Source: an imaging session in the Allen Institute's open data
# One picture in eight wakes the VIP cells in a patch of a resting mouse's primary visual cortex

A mouse watched eight familiar photographs flash for an hour. For six of them, the VIP interneurons in a patch of its primary visual cortex stayed almost silent. A seventh roused them a little. When the eighth began to repeat, their average activity climbed over about five seconds, and they fell quiet within a second or so of its replacement. Of 38 cells, 36 preferred that same picture. In higher visual areas, recorded at the same time, the same class of cell cared less about the picture and more about whether the animal had just stirred.

The mouse made this easy to see. It hardly ran, and it gave up its task after 14 minutes. Running, normally a dominant influence on VIP cells, was out of the way, and so for most of the hour was work.

## The cells and the experiment

VIP cells are inhibitory neurons named for the vasoactive intestinal peptide they make. Other work has established that they mainly inhibit somatostatin interneurons, which in turn inhibit the excitatory pyramidal cells. Active VIP cells can therefore release the local circuit from inhibition. Somatostatin cells inhibit them in return, so the two populations compete. VIP cells are also known to follow locomotion and arousal, and are often treated as a route by which the state of the whole animal adjusts the gain of cortex.

In this Allen Institute session, two-photon microscopy followed 104 VIP cells carrying the calcium indicator GCaMP6f in a six-month-old female. They lay in layer 2/3, 153 to 221 micrometres deep. There were 38 in primary visual cortex (V1), 27 in the lateromedial area (LM), 26 in the anterolateral area (AL) and 13 in the anteromedial area (AM). Each area was sampled in one patch about 0.4 mm wide. A cell is called active here when its fluorescence, with the glow of the surrounding tissue removed, stands four times its noise above rest. Single spikes may well be missed, and absolute percentages and durations depend on this definition.

A picture flashed for a quarter of a second every three quarters of a second, with grey in between. It repeated, typically a dozen times, and then changed. Licking after a change earned water. About one flash in 25 was left out. Five minutes of grey screen came before and after the task, and a short film, shown ten times, ended the session.

The mouse had seen these pictures in 39 earlier sessions and knew the rule: it caught 24 of the first 28 changes. It then caught 8 of 35, stopped licking, and let the last 270 pass. All measurements below come from this one session.

## 1. The cells are mostly quiet, and then active together

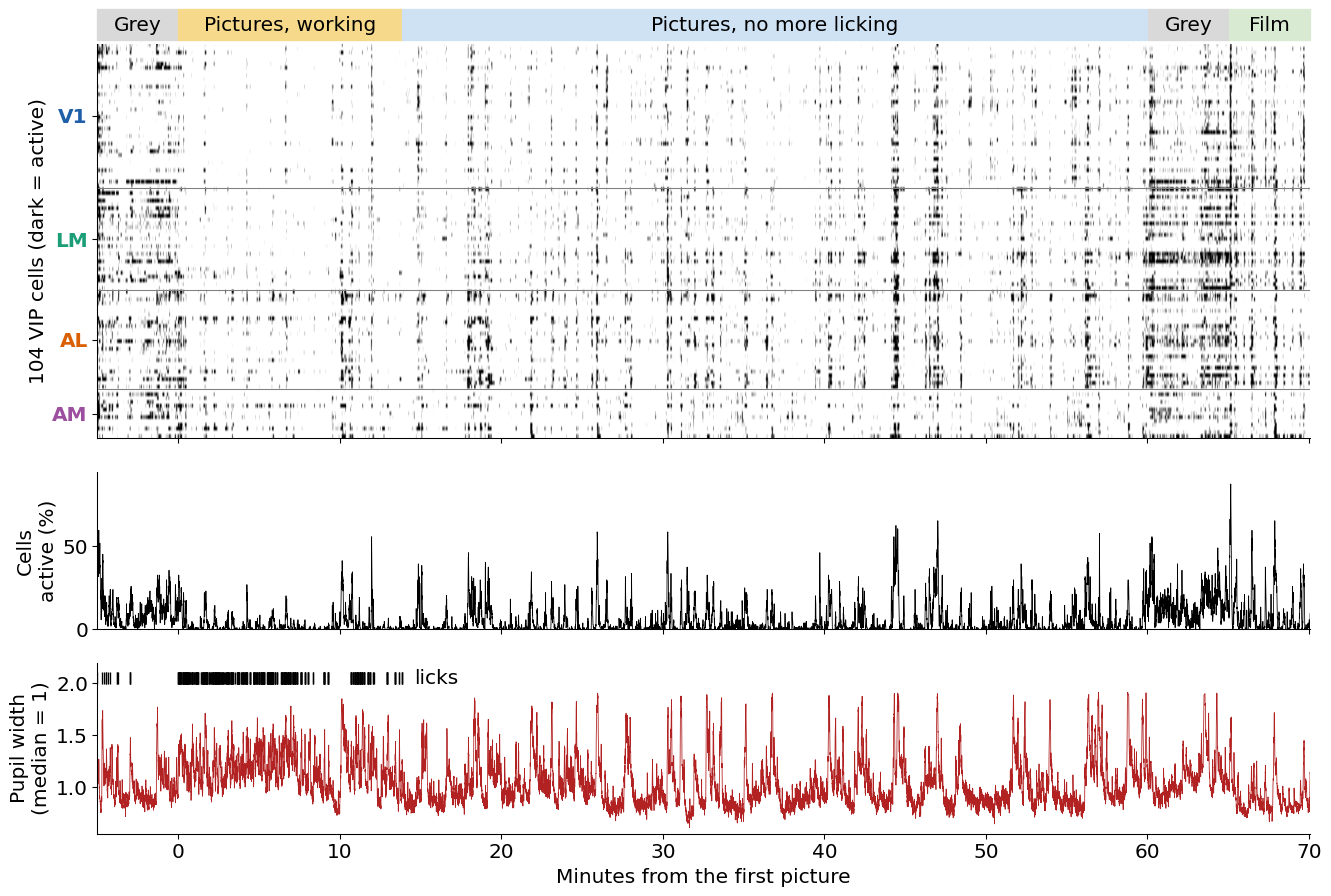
The figure shows every cell across the session, above the share of cells active and the width of the pupil. The flashing pictures held the population down. Cells were active 12.7% of the time on the grey screen and 4.0% of the time during the pictures, although the average pupil was the same. Of the 104 cells, 91 were more active on grey. The level was higher both before the task (9.7%) and after it (15.1%), so steady drift cannot explain the difference. Each flash also left a small dent: nearly half the cells dimmed just after it and hardly any brightened. Suppression of VIP cells by familiar pictures is a known result (Garrett and colleagues, eLife, 2020).

What activity remained came in rare, long events. The median cell produced 0.8 events a minute. A typical event lasted 2.4 seconds and raised fluorescence by a third, but the largest tenth of events carried 53% of all the event signal. Events this long probably reflect sustained firing.

The cells also chose the same moments. For about two fifths of the hour none was active, against 1% expected of independent cells. Yet on 73 occasions at least a fifth were active at once, a level that shuffled activity never reached. Counting their rise and decay, these bursts lasted a median of six seconds, filled 15% of the hour and held 68% of its activity. The largest of the session came five seconds into the first showing of the film, when the pupil widened, the mouse shifted on its wheel and 91 cells were active together. The nine repeats of that opening produced nothing comparable.

The coordination crossed area borders but was tighter within them. Pairs of cells correlated at 0.24 within an area and 0.15 between areas. After allowing for pictures, pupil and movement, the values were still 0.18 and 0.10. LM and AL were the closest partners, at 0.22 almost as close as cells of one area.

A drive common to all four areas thus seems to be topped up by a local one. Mutual inhibition with somatostatin cells could supply the local part, because a few active VIP cells would weaken the brake on their neighbours. A shared local excitatory input would look much the same.

## 2. Neighbouring V1 cells share one favourite picture

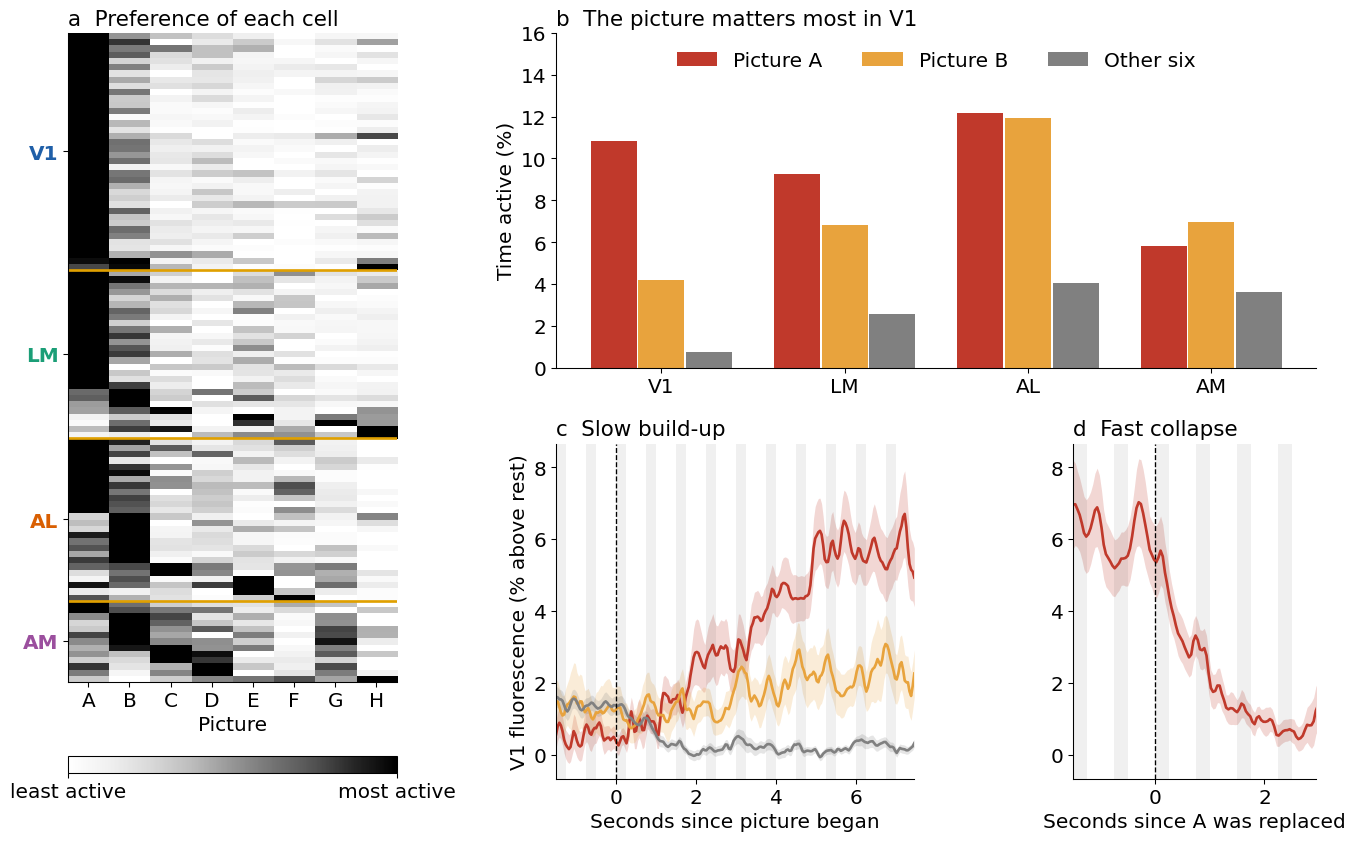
In this figure the pictures are lettered by their overall effect. Each row of panel a is a cell. Picture A was the best of the eight for 36 of 38 cells in V1, 19 of 27 in LM, 12 of 26 in AL and 2 of 13 in AM. Once it had begun to repeat, V1 cells were active 10.9% of the time, against 4.2% for picture B and 0.7% for the other six (panel b). That is a fifteenfold difference between A and the six. The corresponding ratio was 3.6 in LM, 3.0 in AL and 1.6 in AM. In AL and AM, picture B did about as well as A.

Cells that burst together will agree on a favourite partly by accident. But when the picture sequence was slid against the activity, typically 15 V1 cells agreed, and never more than 33. In two separate halves of the data, picture A won in 34 and 35 cells. Arousal does not explain it either. With the wheel still and the pupil small, V1 cells were active 9.7% of the time for A and 0.4% for the six. Of 13 V1 bursts that occurred with a small pupil, 10 fell during picture A, which occupied only 12% of the hour.

Much of picture A's advantage may be that it spares these cells. V1 cells were active 8% of the time on plain grey, not far below their level during A. Other work shows that V1 VIP cells are tuned remarkably alike: they favour low contrast and are suppressed by the high contrast that drives somatostatin cells (Millman and colleagues, eLife, 2020). A reasonable guess is that picture A presents something faint or smooth to the part of the visual field that this patch of V1 sees, and so recruits little inhibition. Higher areas pool over more of the scene, which would blur the distinction. The pictures themselves were not available to test this, and another patch of V1 might well have another favourite.

## 3. The preference takes seconds to build and one flash to undo

Sensory responses commonly fade with repetition. This one grew (panel c, where grey bars mark the flashes and bands show standard errors). V1 cells were active 1.8% of the time during the first two flashes of picture A and 10.9% during the seventh to tenth. Fluorescence rose across that span in 40 of 42 runs of the picture and in 37 of 38 cells, levelling off after about five seconds. The pupil stayed level from the second flash onward. The smooth climb is an average. In about a quarter of runs hardly a cell was active by then, while in strong runs the cells typically came on within about a second, after a delay of two to five seconds.

When one of the six suppressing pictures took over, the signal fell by half in about 0.5 seconds (panel d). That speed argues against the slow rise being a simple pile-up of calcium, and the firing inferred from the calcium signal also grew, about sixfold. This firing pulsed just after each flash ended, and from the seventh flash on the pulses averaged more than twice the level on plain grey. So picture A also drives the cells, directly or by rebound.

VIP cells in V1 are known to grow more active during a sustained stimulus while most somatostatin cells adapt (Heintz and colleagues, Nature Communications, 2022). The same process may operate here across separate flashes. Inhibition that is weak to begin with would wane with repetition until the VIP cells escape, and a new picture would restore it at once through unadapted inputs.

These cells did not announce a change of picture. Across 301 missed changes, no cell was reliably excited. The population dipped instead, mostly when picture A or B had just ended.

## 4. While pictures flash, arousal acts most strongly outside V1

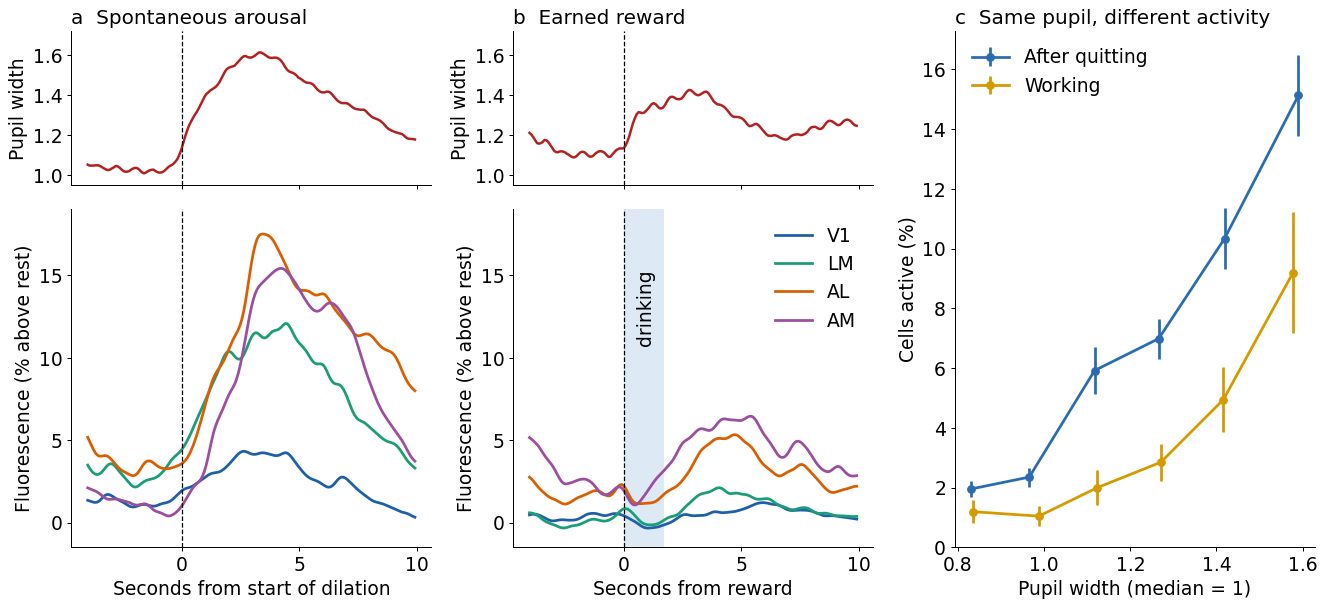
After it quit, the mouse stirred about once a minute. In 45 such episodes the pupil widened to about 1.7 times its usual diameter, usually with a small shuffle on the wheel. The share of active cells rose from 6% to 15% and peaked a little over three seconds after dilation began. In all, 63 cells were reliably excited. Five dimmed slightly, by amounts small enough that tissue movement could be responsible.

V1 responded least (panel a). Averaged over several seconds, fluorescence rose by 2% in V1, 7% in LM, 9% in AL and 10% in AM, where two cells supplied four fifths of the rise. Measured against each cell's own variability, the gap between V1 and the rest was smaller, about twofold. In stretches of data held back for testing, the stimulus sequence predicted 20% of the variance of average V1 activity and no more than 4% in any other area. Pupil, movement and other behaviour predicted 11% in V1, 25% in LM, 42% in AL and 38% in AM.

On the grey screen, V1 was no longer the exception. Its cells were active 6% of the time with a small pupil and 15% with a wide one, a rise comparable to those in LM and AL, though the pupil was wide for only a minute in all. During the six suppressing pictures, the same comparison gave just 0.5% and 3% in V1, against 2% and 17% in AL.

The mouse ran in only three bouts, about 11 seconds in all. During them 28% of cells were active (47% in AL, 15% in V1), compared with 18% at other times when the pupil was very wide. But the bouts ranged from 17% to 43%, within the spread of dilations without running, so running cannot be said to have added anything. The cells that responded most to running were largely those that responded to a wide pupil (rank correlation 0.70).

Pupil dilation is known to track the activity of noradrenaline and acetylcholine fibres in cortex (Reimer and colleagues, Nature Communications, 2016), and these are the likely drivers. The grey-screen result suggests that the signal reaches V1 too, but that the pictures clamp VIP cells more tightly there. Movement-related input may also contribute, since fidgeting and dilation came together.

## 5. Work and reward widen the pupil but leave the cells comparatively quiet

If VIP cells simply reported arousal, they should have been busiest while the mouse worked, when its pupil was on average 16% wider than afterwards. They were not. Activity rose with the pupil in both periods, but at matched, moderately wide pupil sizes, cells were active 3.7% of the time during work and 8.3% after quitting (panel c). The ratio was about 2.3, with a 95% interval of 1.5 to 3.6, and 85 cells shifted in that direction. The difference survived matching for the picture and leaving out the seconds around licks. It was largest in LM and nearly absent in AM.

Reward did surprisingly little (panel b). After the 32 earned rewards the pupil widened by a fifth, while the share of active cells went from 2.1% to 1.6%. Two cells responded briefly around the first lick, when a probable optical artefact could have masked others, and none was reliably excited during drinking. Activity rose only three to five seconds after the reward, mainly in AL and AM, and reliably in eight cells.

This contrasts with mice learning an auditory task, in which reward activates most VIP cells across the cortex (Szadai and colleagues, eLife, 2022). One guess is that a thoroughly expected reward no longer recruits them. Another is that the pictures hold them down, since every reward came just after a change of picture.

The comparison between work and rest needs caution. The mouse quit only once, so engagement is entangled with time and thirst, and the cells were also more active on the closing grey screen than on the opening one. When single dilations were matched by how far the pupil rose, instead of how wide it was, the difference shrank to 4.4% against 5.4% and was no longer reliable. The cells may respond more to a sudden rousing from rest than to a sustained alert state.

## 6. The response to a missing flash needs neither task nor arousal

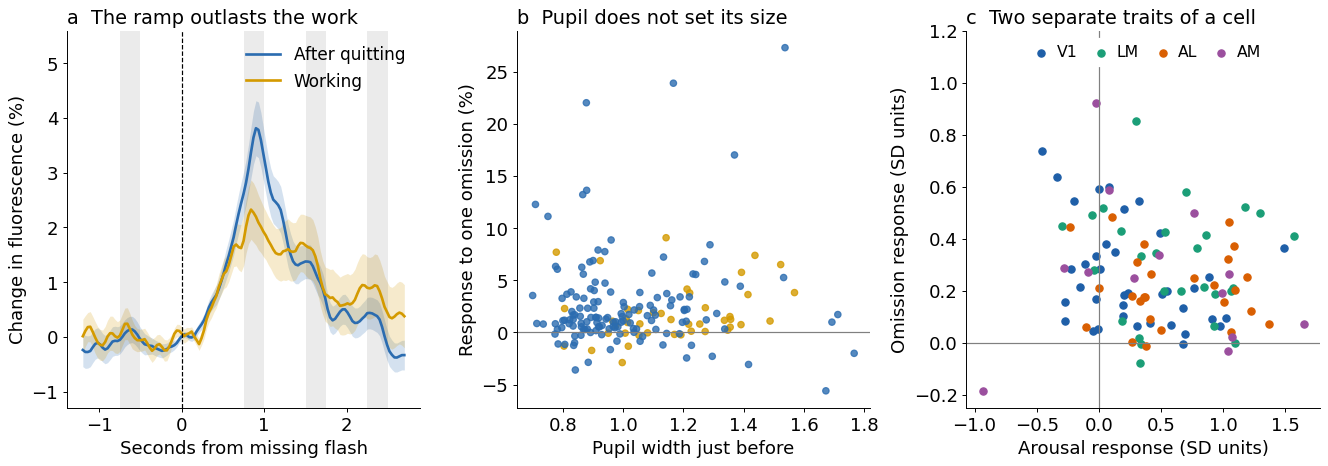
When a flash was left out, activity began to climb about 0.3 seconds after it was due and peaked at about 0.9 seconds, just after the next flash arrived to cut it off (panel a). Across 184 omissions, 72 cells showed this ramp. The ramp is well known in VIP cells. What this mouse adds is that it persists in an idle animal.

The response averaged 1.8% of resting fluorescence during work and 2.7% after quitting, a difference within chance, although inferred firing was about twice as large after quitting. It was unrelated to the pupil just beforehand (rank correlation 0.03, panel b). It was at full size, 2.7%, in the 82 omissions when the mouse sat still with a small pupil.

The smooth average hides a very uneven signal. A typical omission brought only three or four cells newly above threshold. A typical responsive cell crossed it on 7% of omissions, compared with about 2% of ordinary flashes. The strongest tenth of omissions supplied 48% of the summed response. A downstream neuron would learn little about any one missing flash from any one of these cells.

The simplest account is release from suppression: an omission is a slightly longer stretch of grey. The cells that gained most on the long grey screen did tend to have larger ramps, but only weakly (rank correlation about 0.2, allowing for the overall size of each cell's signal). Electrical recordings in this task find that visual cortical firing ramps straight through an omission, without a step at the expected time (Nitzan and Buzsáki, Science Advances, 2025). A learned expectation that runs without attention is not excluded, because the rhythm of the flashes never varied.

## 7. Arousal and omission responses are largely separate traits of a cell

One might expect some VIP cells simply to be more excitable and to answer everything. Instead, a cell's response to arousal said almost nothing about its response to omissions (panel c, where each response is scaled by that cell's variability). Both traits were stable, correlating at 0.75 and 0.64 between separate halves of the trials. Between the two traits the correlation was only −0.19, or +0.19 without the scaling. Forty-two cells responded to both, where independent assignment predicts 44.

The cells formed a continuous cloud, with no sign of two distinct classes. One possible explanation is that sensitivity to neuromodulators and the strength of visually driven inhibition are set separately in each cell. Whether this reflects molecular subtypes of VIP cell is unknown.

## What this suggests about the circuit

In this resting mouse, VIP cells were held down by familiar pictures and let go in three ways: by a gap in the stream, by the repetition of a favoured picture, and by the animal stirring. While pictures flashed, their identity mattered most in V1 and the stirring most in the higher areas. If these cells disinhibit their neighbours as they do elsewhere, cortical gain would be raised for seconds at a time, by an amount that depends on what each patch had recently been shown. That last step is inference, since neither somatostatin nor pyramidal cells were recorded. With one patch per area in one animal, the differences between areas could also partly reflect where in the visual field each patch happened to look.

